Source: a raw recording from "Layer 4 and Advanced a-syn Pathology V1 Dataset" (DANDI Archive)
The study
Alpha-synuclein preformed fibrils, which seed Lewy-like aggregates, were injected into mouse primary visual cortex (V1), and neuronal calcium was imaged there in vivo months later. The collection was made to follow activity in layer 4 and, in another mouse line, at an advanced stage of pathology.

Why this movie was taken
It is one of many runs, not chosen for what it shows. Live Scnn1a-Cre:GCaMP8s mouse 1844, 4 months after injection; the file does not say whether it received fibrils or was a control. The run is labelled DG, read as drifting gratings; stimulus times are not stored. Two-photon imaging of GCaMP8s, targeted mainly to layer 4 excitatory neurons: it brightens when they fire and does not label aggregates. Left: fluorescence, fixed contrast. Right: same field, dF/F above each pixel's 30th percentile in this clip, black 0% to white +66%; fine speckle is noise and embossed edges are tissue motion. Recorded at 10 Hz; four raw frames averaged per movie frame (0.4 s), 150 frames, 0 to 59.6 s, excerpted from later in the run (raw frames 867-1466 of 1500). Rigidly aligned, downsized and smoothed, so brief events are blurred. Scale not recorded; the view may be rotated or mirrored.

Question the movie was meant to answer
Which cells in the field change in calcium signal during the run, when, and how are these changes distributed in space and time?

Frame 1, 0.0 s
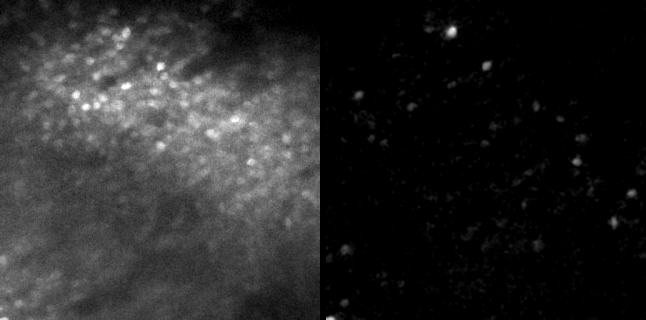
The cells filmed are mainly layer 4 excitatory neurons of mouse V1, which receive visual input from the thalamus and relay it to other layers, largely layer 2/3. When they spike, calcium enters through voltage-gated channels and binds GCaMP8s, so brightening reports recent firing; the signal then falls over a fraction of a second or more as calcium is cleared. In healthy V1, gratings drive cells tuned to their orientation, and mouse V1 mixes those preferences among neighbours. Fibril-seeded alpha-synuclein could disturb this by altering synapses or excitability, but aggregates are not labelled and this mouse's treatment is unknown.

The labelled somata crowd into an oblique band, with a smaller group in one corner, probably because the focal plane cuts the curved layer at an angle or because expression is uneven. Dark gaps within the band are probably blood vessels.

At this moment activity is sparse: roughly a dozen or so separate somata stand above their own baselines, strongest in one near the band's upper edge and one at the opposite corner, while most neighbours are quiet. Several cells bright in raw fluorescence show little dF/F, so resting brightness reflects expression or basal calcium as much as firing. Whether a grating is on cannot be told.

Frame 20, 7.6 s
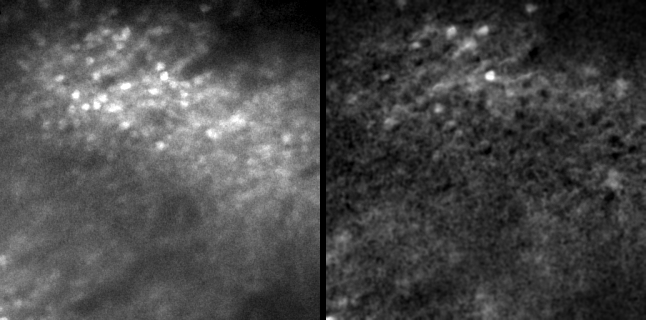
The layer 4 neurons fire in two sparse bouts with different membership. By 1.2 s about half a dozen neighbouring somata toward the band's far end and a pair in the opposite corner group are bright. Most have faded by 2.4 s, and the field is nearly silent at 4.0 s, as expected when firing stops and calcium is cleared, although one far-end soma stays above its surroundings throughout, to about 6 s. At 5.2 s the corner pair returns, but the strongest cells now lie near the band's upper edge, and by 6.4 s activity there outlasts that at the far end. There the tissue between the active somata also glows, so local neuropil calcium probably rises with them. The repeated co-activation of separated cells suggests shared input, perhaps a grating, though spontaneous activity or a behavioural state change could do the same.

At 7.6 s one soma just below the upper-edge vessel gap fires strongly, brightening in raw fluorescence too. Few others do: the whole field, including cell-poor tissue, brightens by about a fifth from 6.8 s, but this is not population-wide somatic firing. In-plane tissue displacement is only a fraction of a pixel, so sideways movement does not explain it well. Neuropil calcium, which in layer 2/3 of V1 fluctuates coherently over at least 200 µm (PMC5519560), or a change of focus or brightness could.

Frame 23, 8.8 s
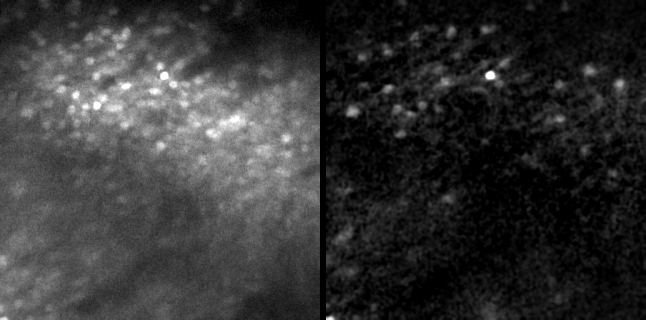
One layer 4 neuron keeps firing strongly while a scattered set of others joins it. The soma below the vessel gap stays at the top of the dF/F scale from 7.6 to 8.8 s and is bright in raw fluorescence too. Relative to the tissue around it, its signal still climbs over this time, from about 25% to 45%, so this cell is probably spiking repeatedly rather than decaying from one burst.

The two upper-edge cells active at 7.6 s weaken as others rise. One soma at the band's outer end is clear by 8.4 s, and by 8.8 s more than a dozen modestly active cells span the band, including new ones at its opposite end. Recruitment is therefore staggered and dispersed, with quiet cells in between. That would suit mixed tuning to a shared input, but spontaneous activity fits equally well.

The diffuse rise subsides from 8.0 s, even where few somata lie, while the number of active somata grows. It therefore does not simply sum the labelled somatic firing. Neuropil calcium or a change of focus or brightness remains possible; in-plane movement is small and does not fall with it.

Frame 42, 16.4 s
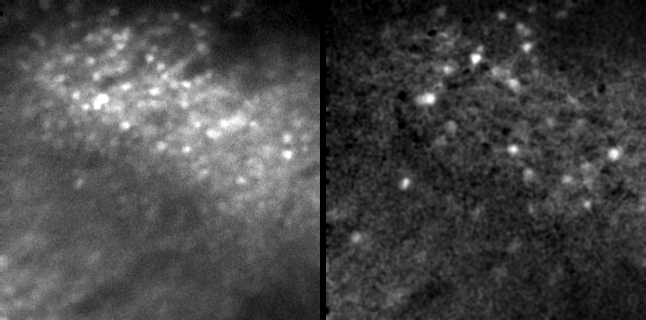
The layer 4 neurons complete one bout, fall nearly silent, then begin another with partly different members. The soma below the vessel gap still fires strongly at 10.0 s, when a close neighbour and a few upper-edge cells join it. Against its surroundings it peaks around 10.8 to 11.2 s and halves by about 12 s; its neighbour declines over the same time and is weak by 12.8 s. The first soma then keeps a remaining glow of about a quarter above its surroundings to 14.0 s, which probably reflects occasional spikes or slow calcium clearance.

Around 13.6 to 14.0 s only three to five cells stand clear, a real lull rather than an effect of a dimmer field. By 15.2 s the neighbour fires strongly again with a cluster at the upper edge, but the first soma does not regain its peak, so the two are not locked together. By 16.4 s activity has shifted to a compact pair inside the band, several cells toward its far end and one outside it. This turnover could follow a changing grating orientation or spontaneous ensembles. The broad rise at 16.4 s lies over many dark pits, which fall mainly on bright resting somata that gain less than the light around them, so only the strong, discrete somata are secure.

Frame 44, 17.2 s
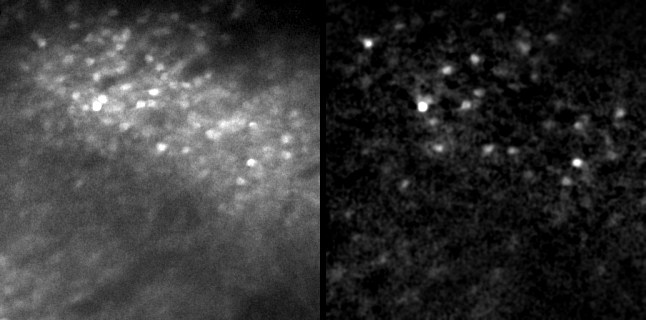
The layer 4 neurons swap one sparse active set for another in under a second. Of the compact pair inside the band, the member that dominated at 16.4 s fades while its touching partner climbs to the top of the dF/F scale by 17.2 s and brightens in raw fluorescence. Near the far end, one strong soma is almost gone by 17.2 s as a nearby cell rises from 16.8 s to become one of the brightest. A soma at the opposite, outer end also switches on, while the cell outside the band dims.

The losses suit spiking that stops while GCaMP8s decays; the gains require new spikes. Adjacent cells with opposite timing fit mixed tuning, perhaps as a grating changes or drifts, but spontaneous turnover remains possible.

The tissue shifts by about half a pixel at 16.8 s and still more at 17.2 s, which accounts for the heavy embossing. The broad rise nevertheless collapses by 17.2 s, so displacement alone does not set it; neuropil calcium, focus or brightness must contribute. The discrete somata at 17.2 s are more trustworthy than the modest ones at 16.8 s.

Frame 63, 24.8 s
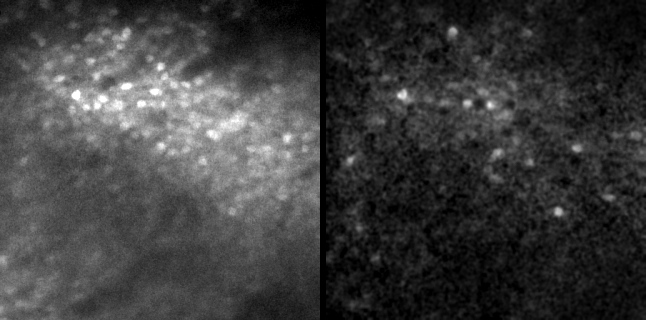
The layer 4 neurons let one bout decay over about two seconds, then recruit a new set whose members differ in how long they stay active. The cells of 17.2 s look faint at 18.4 s mainly because the whole field dims; against their surroundings they still hold about four-fifths of their signal, then fall by more than half by 19.6 s. The bright far-end soma follows this course, strong to 18.8 s and weak by 19.6 s. In the compact pair, both partners are active at 18.4 and 19.6 s, so their timing overlaps despite the earlier exchange of dominance.

By 20.8 s a mid-band soma fires strongly, along with a close neighbour, upper-edge cells and several in the corner group. The corner cells have mostly faded by 22.4 s, while the mid-band pair and one upper-edge cell stay bright before dimming by 23.6 s. That upper-edge cell has been active since about 16 s and strengthens to a peak near 21.6 s, so it bridges both bouts. Continued spiking probably sustains it, whether from preferred visual input or recurrent drive.

At 24.8 s a different soma brightens toward the outer end, also in raw fluorescence, and a far-end cell active since about 20 s strengthens again. A diffuse glow surrounds the mid-band cells, with dark pits where bright resting somata stay behind it. The tissue is almost still, so local neuropil calcium is the likelier source there.

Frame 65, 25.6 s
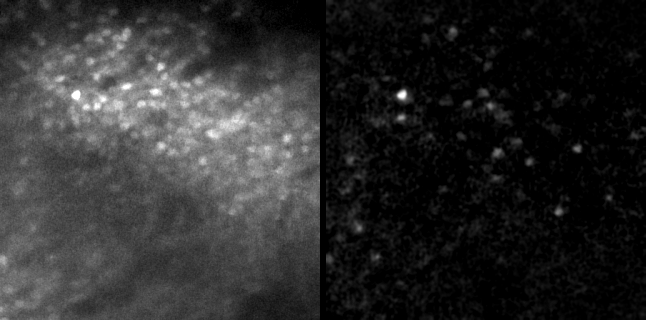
The layer 4 neurons narrow to a few active cells, led by one at the band's outer end that keeps firing. The soma that was brightening at 24.8 s reaches the top of the dF/F scale by 25.2 s and stays there at 25.6 s, bright in raw fluorescence too. This rise implies new spikes, and the hold suggests continued firing, though saturation hides its detail. A close neighbour just below it switches on by 25.2 s and persists, so the two may share input, while a modest soma near the corner group becomes clearer by 25.6 s.

Meanwhile the far-end cell and the one near the upper edge fade, as expected when spiking stops and GCaMP8s decays. A few cells inside the band stay moderately active.

The mid-band pair dims, and the pits beside it vanish as the diffuse light falls across the field, even where somata are sparse. The tissue hardly moves over this time, so the fall is not movement ending. Local neuropil activity subsiding, or a change of focus or brightness, suits it better, and part of the pair's dimming belongs to that background.

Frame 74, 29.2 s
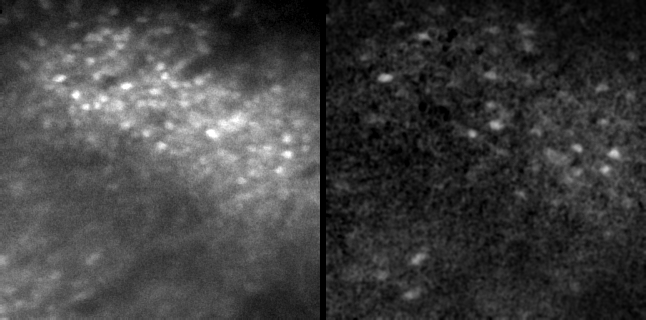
The layer 4 neurons let one bout run down to near silence, then start another with mostly different members. The outer-end soma dims from 25.6 s but stays visible to 28.0 s, slower than GCaMP8s alone would decay, so its firing probably tapers off; its neighbour below is lost by 26.4 s. Its soma stays bright in raw fluorescence even with no dF/F at 29.2 s, so part of that brightness is baseline.

Only one upper-edge cell fires clearly in the lull, at 26.8 to 27.2 s. By 28.8 s the next bout engages cells inside the band, a far-end cluster and a pair in the corner group. Within the cluster, one soma peaks at 28.8 s and its neighbour overtakes it by 29.2 s, when another outer-end cell also switches on. One far-end cell from the earlier bout returns.

Such near-simultaneous recruitment across the field suggests a shared drive, visual or state-related. Beyond the field-wide rise, the tissue around the far-end cluster brightens by a further 8 to 9% at 28.8 s while the outer part of the band does not, so neuropil there is probably active with its cells. The tissue also shifts by about half a pixel at 28.8 s, so weak embossed signals are uncertain.

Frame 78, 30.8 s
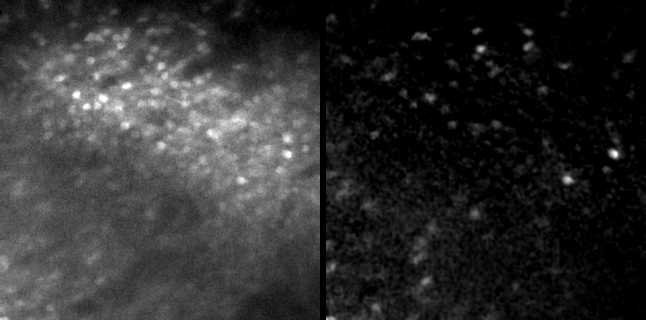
The layer 4 neurons carry the bout on by changing members, as firing passes to a new far-end soma and then to the upper edge. The outer-end cell fades sharply by 29.6 s and the cells inside the band dim more gradually. A previously quiet far-end soma appears at 29.6 s and is near the top of the dF/F scale by 30.0 s, then holds through 30.4 s with only slight dimming at 30.8 s, so it probably fires repeatedly. Several upper-edge cells join between 30.0 and 30.4 s, and in the corner group a soma beside the earlier pair becomes the clearest.

One far-end cell active since the bout's start brightens again at 30.8 s, while its neighbour below fades. It nearly doubles against its surroundings while the diffuse light falls, which indicates renewed spiking. That fall spans cell-poor tissue and coincides with the largest tissue shift of the bout, so movement, focus and fading neuropil calcium cannot be separated here, and it exaggerates the dimming of weaker cells. The staggered turnover fits mixed tuning or spontaneous ensembles.

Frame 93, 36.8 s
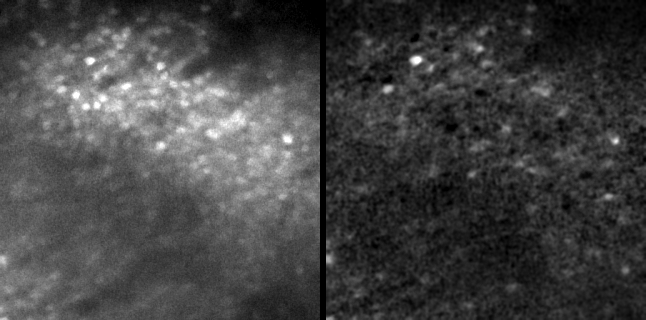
The layer 4 neurons run through one more bout, subside gradually, then recruit a new set, while one upper-edge soma bridges both. The strong far-end cells of 30.8 s are largely gone by 32.0 s, when a corner-group soma fires strongly along with several cells inside the band. Others inside the band and at the far end become clearer by 32.8 s. These cells then lose about half their signal by 34.8 s and most of it by 35.2 s. The field itself dims sharply at 34.0 and 34.8 s, so those frames look more silent than the somata really are; the lull is deepest at 35.2 s.

The upper-edge soma, active since about 30 s, instead intensifies and peaks between 33.2 and 34.4 s at around 70% above its surroundings. It remains bright through 36.0 s. GCaMP8s decay alone should not last that long, so it probably keeps spiking through the lull, through intrinsic excitability or its own inputs.

By 35.6 s a quiet soma toward the outer end switches on, and it reaches the top of the dF/F scale and brightens in raw fluorescence by 36.8 s. A nearby cell joins it, and one cell inside the band briefly fires again. The tissue shifts by about 0.6 pixel at 36.8 s, which may exaggerate the upper-edge soma's final dimming.

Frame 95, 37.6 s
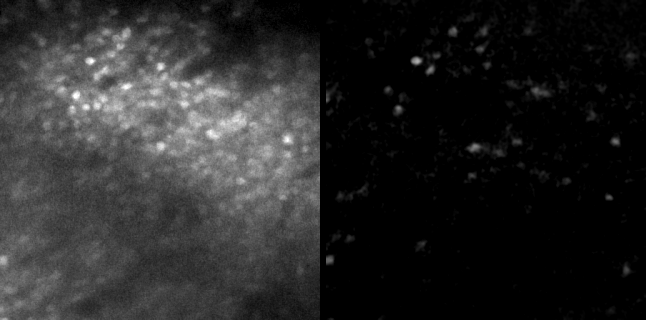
The layer 4 neurons extend this bout by adding members while the first recruits weaken. The outer-end soma stays near the top of the dF/F scale through 37.2 s and is still the strongest at 37.6 s, so its spiking is probably tapering rather than over. A touching neighbour below it rises by 37.2 s, as does a soma at the band's inner margin, and both remain visible at 37.6 s. The nearby cell that joined at 36.8 s fades, while another close to it emerges by 37.6 s and also appears in raw fluorescence.

That last gain is the most secure sign of new firing, because it occurs as the diffuse light falls across even cell-poor tissue. The same fall, a sixth of the field's brightness in 0.4 s with little tissue displacement, exaggerates the dimming of the other cells: against their surroundings the active somata hold their mean signal. It is fast for calcium clearance alone, so a focus or brightness change probably adds to any fading neuropil signal. Nearby cells joining at different moments could reflect differing visual tuning or a spontaneous ensemble.

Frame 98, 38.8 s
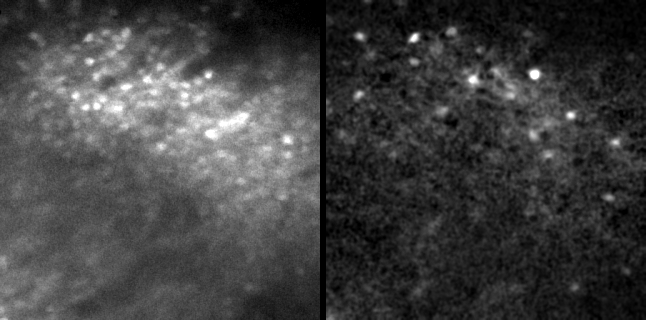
The layer 4 neurons let one bout die away, then recruit a largely new set across the band within about 0.8 s. By 38.0 s the outer-end soma that led the last bout looks dim, partly because the field is dark: it still stands about a quarter above its surroundings, and the true lull comes at 38.4 s, when only about half a dozen cells are clear.

At that moment an upper-edge soma beside the vessel gap already fires strongly and an outer-end cell begins to rise. At 38.8 s both are near the top of the dF/F scale and bright in raw fluorescence, joined by a mid-band soma, another outer-end cell and several toward the far end. Such rapid recruitment of separated cells suggests shared drive, perhaps a grating or a change in behavioural state. The far-end pair instead bridges the lull, so its firing probably continues at a low rate.

The diffuse rise returns across the field, but it is strongest along the band beside the vessel gap and the newly active cells, 6 to 9% beyond the field-wide change. Local neuropil calcium probably rises with these somata. The raw brightening of the clustered cells toward the far end may partly reflect that glow, since their dF/F is modest.

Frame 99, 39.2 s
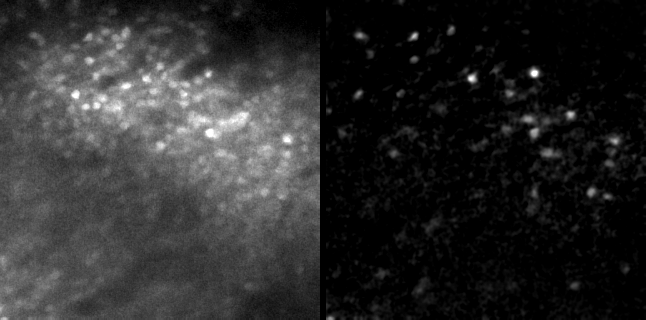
The layer 4 neurons sustain this bout and add a few members toward the band's far end, while the cells that started it mostly hold. The upper-edge soma beside the vessel gap and the mid-band soma stay near the top of the dF/F scale, and against their surroundings they hold or gain, so they probably keep spiking. The outer-end cells look dimmer but remain clear.

A far-end soma that was not distinct at 38.8 s is now bright and also appears in raw fluorescence. In the cluster between mid-band and the far end, one soma holds its signal and another emerges just above it. These gains stand out although the diffuse light falls around them, which favours new firing. Staggered joining fits shared drive reaching cells with different tuning or thresholds, or a spontaneous ensemble.

The tissue is displaced here by almost 0.8 pixel, so weak or elongated signals are less certain than the round, strong somata. The fall of diffuse light spans cell-poor tissue and takes the cluster's merged raw brightness with it; it also exaggerates the dimming of weaker cells.

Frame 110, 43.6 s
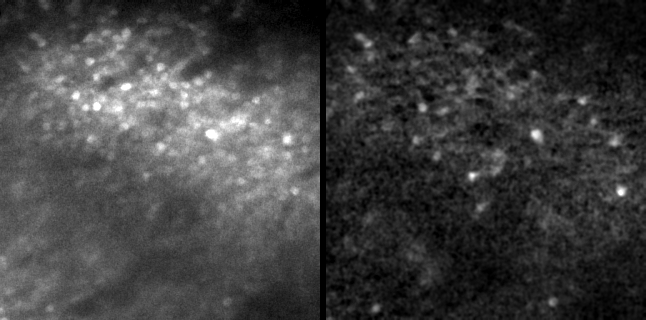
The layer 4 neurons wind this bout down over about 3.5 s, then start another with mostly different members, while at least three cells bridge much of the interval. The mid-band soma fades by 40.0 s, along with most of the cluster. By 40.8 s new somata inside the band and at its outer end are active, and most of them weaken by 41.6 s.

The upper-edge soma beside the vessel gap stays 40% or more above its surroundings through 42.8 s, longer than GCaMP8s decay from one burst should allow, so it probably keeps spiking before dropping at 43.2 s. An outer-end cell and another upper-edge cell also persist, the latter strongest around 42.0 to 42.4 s. One cluster soma dips and recovers, but mostly in step with the whole field, so repeated bursts cannot be inferred from it. A far-end cell fires from about 42.0 s, peaks at 42.4 s and is fading by 43.6 s. The dark field at 42.4 to 42.8 s makes this lull look deeper than it is, since eight to a dozen cells still stand out.

At 43.6 s a far-end soma and another at the band's inner margin switch on; the former also appears in raw fluorescence. The tissue shifts by about 0.6 pixel, so weaker gains are uncertain. Successive recruitment could follow changing visual drive or spontaneous ensembles.

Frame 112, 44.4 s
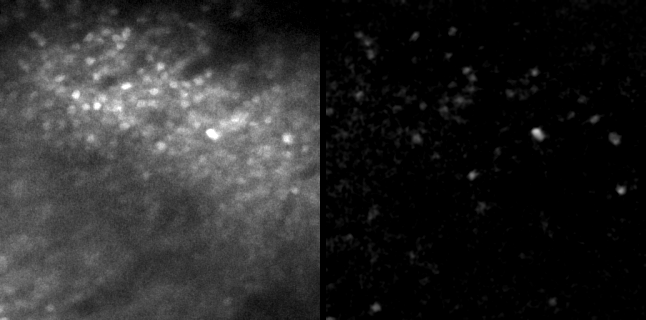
The layer 4 neurons keep this bout alive in only a few cells, and none of them is a strong new recruit. The cluster soma between mid-band and the far end peaks around 44.0 s, remains the most active at 44.4 s and stays bright in raw fluorescence, so it is probably still spiking. The far-end and inner-margin somata that switched on at 43.6 s dim steadily but remain distinct, consistent with brief firing followed by GCaMP8s decay. A soma inside the band toward the outer end fades by 44.0 s.

Near the far end, one modest cell weakens while a close neighbour holds its signal, and a small group inside the band stays faintly visible. These cells persist although the surrounding dF/F drops sharply between 44.0 and 44.4 s, so their signals are probably real. That drop includes cell-poor tissue and proceeds while displacement lessens, so it mixes any fading neuropil calcium with a focus or brightness change that the movie cannot resolve. It exaggerates the dimming of the somata.

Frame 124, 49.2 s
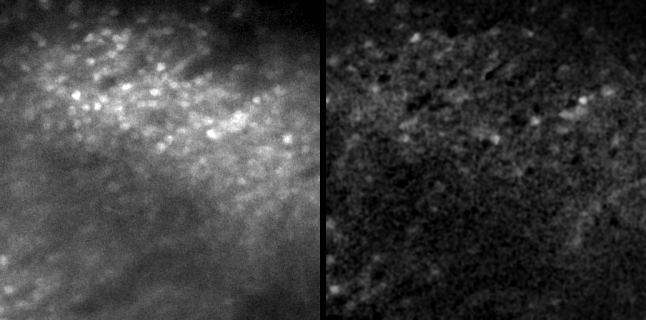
The layer 4 neurons let the last bout run down to near silence by about 46.0 s, then start a new one led by a soma not active in the lull. The cluster soma fades to a trace by 46.0 s, while a far-end soma that is bright in raw fluorescence stays active until 46.8 s, probably through continued spiking.

A soma on the band's upper edge toward the far end appears weakly at 46.8 s and jumps to the top of the dF/F scale by 47.2 s, brightening in raw fluorescence, with two weaker neighbours along that edge at 47.6 s. At about 70% above its surroundings it is among the strongest events so far. It holds to 47.6 s, then declines steadily to below 30% by 49.2 s, roughly halving in 1.5 s. A short burst and then slackening spikes would give this course.

By 49.2 s, activity includes a patch just below it, a corner-group soma and the cell just above the now-quiet cluster soma, which was also active at 45.2 s. These neighbours therefore fire partly independently. The diffuse rises at 45.2 and 49.2 s cover cell-poor tissue and involve modest displacement, so neuropil calcium, focus and brightness all remain possible sources, and the patch is less certain than the discrete somata.

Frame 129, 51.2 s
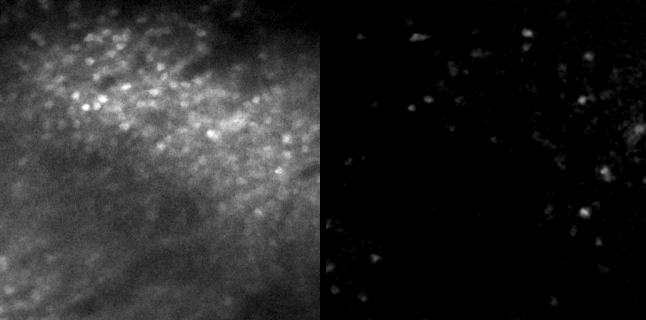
The layer 4 neurons replace most of this bout's members within about 1.5 s, while one upper-edge soma toward the far end bridges the change. That soma stays distinct from 49.2 to 51.2 s, so after its earlier slackening it probably keeps spiking at a lower rate. The cell above the quiet cluster soma peaks at 49.6 s and fades by 50.0 s, and the corner-group soma weakens soon after. The patch below the upper-edge soma outlasts the background dip at 49.6 s, so it was probably partly real calcium.

Two other upper-edge somata are strong by 50.4 s. By 50.8 s two far-end cells and an adjacent pair inside the band switch on, also in raw fluorescence, which requires new spikes. This stepwise spread fits a changing visual drive or a spontaneous ensemble.

At 51.2 s the background falls to the display floor everywhere, including cell-poor tissue, more like a focus or brightness change than synchronized silencing. The surviving somata are secure, but their dimming is exaggerated.

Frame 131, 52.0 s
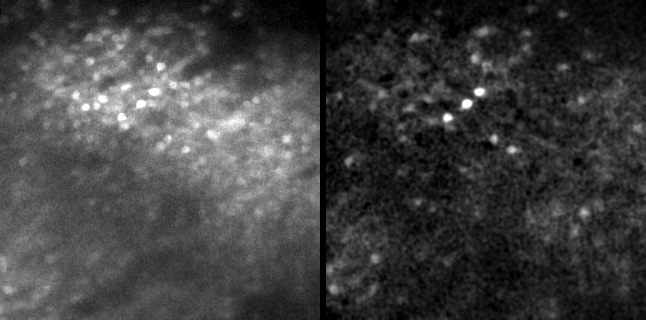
The layer 4 neurons pass this bout from the far end to a tight group inside the band within 0.8 s. Two neighbouring somata, barely detectable at 51.2 s, fire strongly by 51.6 s. A third beside them, only faint then, joins them at the top of the dF/F scale by 52.0 s, and all three brighten in raw fluorescence. Two cells at the band's lower margin rise more gradually over the same period. These gains greatly exceed the diffuse rise, so they require new spikes.

The two earlier far-end cells and the adjacent pair inside the band weaken even though the background is rising, so their decline is probably real: spiking stops or slackens and GCaMP8s decays. Close neighbours firing together probably share input or recurrent excitation, but whether a grating drives them is unknown.

The background rise covers cell-poor tissue, with only modest displacement. Its dark pits fall mainly on bright resting somata that gain less than the light around them, which fits a diffuse source such as neuropil calcium or out-of-focus light, so weaker upper-edge gains remain uncertain.

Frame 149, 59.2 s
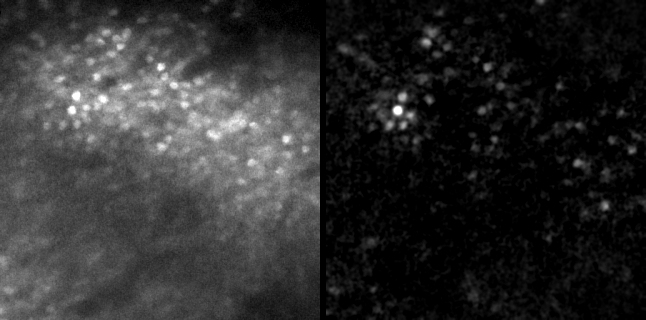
The layer 4 neurons reach the most active stretch of the clip at about 53 to 54.5 s, then pass firing through small groups to a compact cluster toward the band's outer end. At 53.2 to 54.0 s more than two dozen somata stand clear of their surroundings, about a dozen of them strongly. An upper-edge soma and a corner-group soma fire strongly by 53.2 s; another upper-edge cell, the strongest event of the clip at about 90% above its surroundings, and one at the outer end join by 54.0 s. The tight trio decays unevenly: two members weaken by 53.2 s while the third stays strong through 54.4 s and halves by 55.6 s. A mid-band soma is bright near 56.8 s, and a cell beside the vessel gap near 58.0 s.

One member of the outer-end cluster is already modestly active from 53.2 s. A neighbour joins abruptly by 56.4 s, about five cells are clear by 58.0 s, and one dominates at 59.2 s, bright in raw fluorescence. Because it stands out as the background falls, its new spiking is secure. Shared input or local recurrent excitation could recruit such neighbours. One far-end soma stays visible from 55.6 to 59.2 s, probably by repeated firing.

The background's rises and falls again span cell-poor tissue, and their source, whether neuropil calcium, focus or brightness, is not resolved. Turnover alone cannot separate grating responses from spontaneous ensembles, nor reveal pathology.

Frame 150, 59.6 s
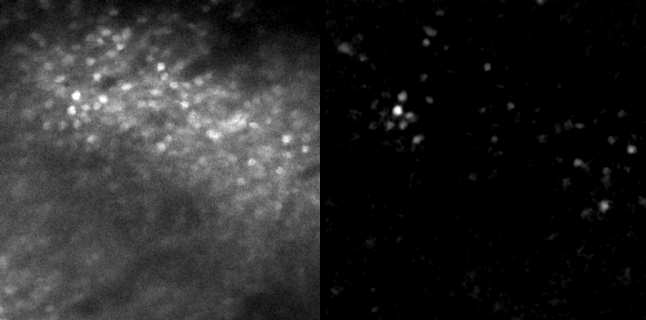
The layer 4 neurons end the clip with the outer-end cluster still active and at least two cells gaining signal. The dominant soma stays at the top of the dF/F scale and bright in raw fluorescence, so it is probably still spiking, though saturation could hide a small decline. Its four close neighbours dim together but remain distinct.

A soma just below this cluster, only faint at 59.2 s, becomes clear and also brightens in raw fluorescence. A far-end cell near the field's edge strengthens too, while the lasting far-end soma dims only slightly. Because the surrounding dF/F falls to the display floor, these gains probably reflect new spikes. Local recruitment beside the cluster fits shared input or recurrent excitation, but the distant gain shows that activity is not confined there.

The background drop spans cell-poor tissue, again suggesting a focus or brightness change, so the shared dimming of the cluster's neighbours and upper-edge cells cannot all be read as reduced firing.

